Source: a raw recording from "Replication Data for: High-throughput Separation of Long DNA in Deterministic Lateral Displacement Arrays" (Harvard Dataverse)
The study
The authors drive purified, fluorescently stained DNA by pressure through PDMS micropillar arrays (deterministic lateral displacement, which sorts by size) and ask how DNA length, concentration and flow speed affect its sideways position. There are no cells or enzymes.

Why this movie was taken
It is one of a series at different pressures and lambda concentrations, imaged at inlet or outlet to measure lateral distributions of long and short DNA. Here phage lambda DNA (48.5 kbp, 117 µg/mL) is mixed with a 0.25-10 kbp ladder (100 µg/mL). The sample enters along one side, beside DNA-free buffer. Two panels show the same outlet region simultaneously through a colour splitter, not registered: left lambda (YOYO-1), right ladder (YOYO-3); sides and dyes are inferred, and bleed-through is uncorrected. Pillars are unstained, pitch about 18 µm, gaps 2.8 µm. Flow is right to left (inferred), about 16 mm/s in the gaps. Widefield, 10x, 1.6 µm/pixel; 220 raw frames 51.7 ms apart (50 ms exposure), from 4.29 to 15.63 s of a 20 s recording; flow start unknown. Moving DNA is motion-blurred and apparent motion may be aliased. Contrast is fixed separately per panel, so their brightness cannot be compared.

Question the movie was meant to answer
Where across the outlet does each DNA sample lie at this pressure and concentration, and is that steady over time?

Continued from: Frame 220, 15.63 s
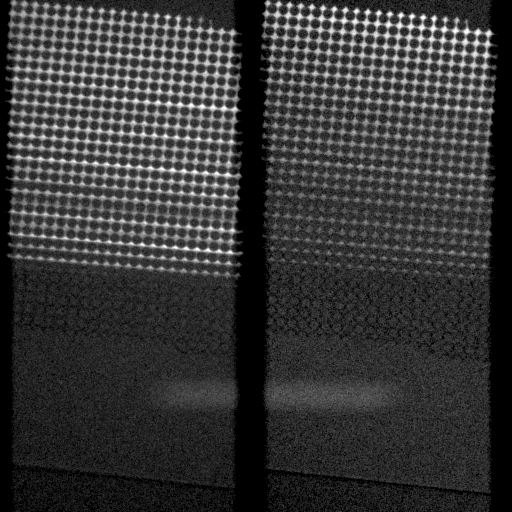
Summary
Purified lambda and short ladder DNA are pushed through pillars, where size-dependent bumping should carry long molecules along tilted rows toward the buffer. Throughout, lambda spans a broad band from the sample side across more than twenty rows, while the ladder is densest on the sample side and thins outward.

Within its band lambda never settles. Streams commonly last only one to three exposures, about 0.05–0.15 s. They are already changing rows by 4.45–4.55 s, reach furthest outward at 8.02–8.22 s, and split around a depleted row at 9.16–9.4 s. The three outermost rows fall to about half their usual signal at 12.26 and 13.45 s and soon refill, and rows are still changing at 15.63 s. Changes at the upstream end reach the downstream end about an exposure later, and a bright object crosses the same way at 14.02–14.08 s, so the flow direction is clear and row loading is set upstream. Rows rise and fall largely independently, and the mid-band does not gain when the outer rows lose. Crowded, stretched lambda coils probably interact elastically or entangle upstream, but clumped supply is not excluded.

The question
The movie answers this partly. Lambda reaches from the sample side to an abrupt outer limit beside the DNA-free lanes. That limit wavers by a row or two without net drift (4.29, 8.22, 12.26 and 15.63 s), so lambda's overall position is steady over 11 s. Its distribution among rows is not: signal varies by nearly half in the edge rows but only by several per cent near the sample side.

The ladder's gradient toward the sample side is steady. Its true outer limit stays unclear, because its faint lines copy lambda's streams. Bleed-through contributes, but the bright object is copied much more weakly than the streams (14.02 s), and the ladder's fluctuations per unit of lambda nearly double toward the sample side. Some short DNA, or its dye, therefore probably travels with lambda. Panel sides and dyes are inferred, and conditions before 4.29 s are unknown.

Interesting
1. Lambda loads rows in collective groups, which could reflect an elastic flow instability. The same authors report that concentrated DNA forms dense, stretched waves in pillar arrays (PMC10603618) and that these interfere with this kind of sorting (PMC10893274). Companion recordings agree: the same mixture at 10 mbar keeps almost steady, smooth rows, though little sample is replaced in that time, while 500 mbar, and twice the lambda at 1000 mbar, give shifting streams. Dilute lambda at 3000 mbar shows weaker fluctuations without sharp streams, so supply or the pump may also contribute. Test with faster imaging at inlet and outlet together, and tracer beads to show whether the flow itself fluctuates.

2. Much lambda is not fully displaced. At 10 mbar the same mixture has its dense lambda band displaced well away from the sample side, reaching the far edge of the array; at 2000 mbar lambda fills the sample side too. Fast flow therefore probably spoils the separation, because coils stretch and slip between pillars or because unstable flow mixes the rows. Shearing of long molecules is also possible. Keeping to one row across this short view, about twenty pillars, does not prove bumping. Test with lambda alone, inlet profiles and gel sizing of collected fractions.

3. A compact bright object runs along one row about four rows beyond lambda's edge (14.02–14.08 s), and a fainter one crosses buffer lanes in the 500 mbar recording. They could be DNA aggregates displaced further than single coils. With so few events, I have low confidence in their identity. Test by counting such objects before and after DNase or filtration.

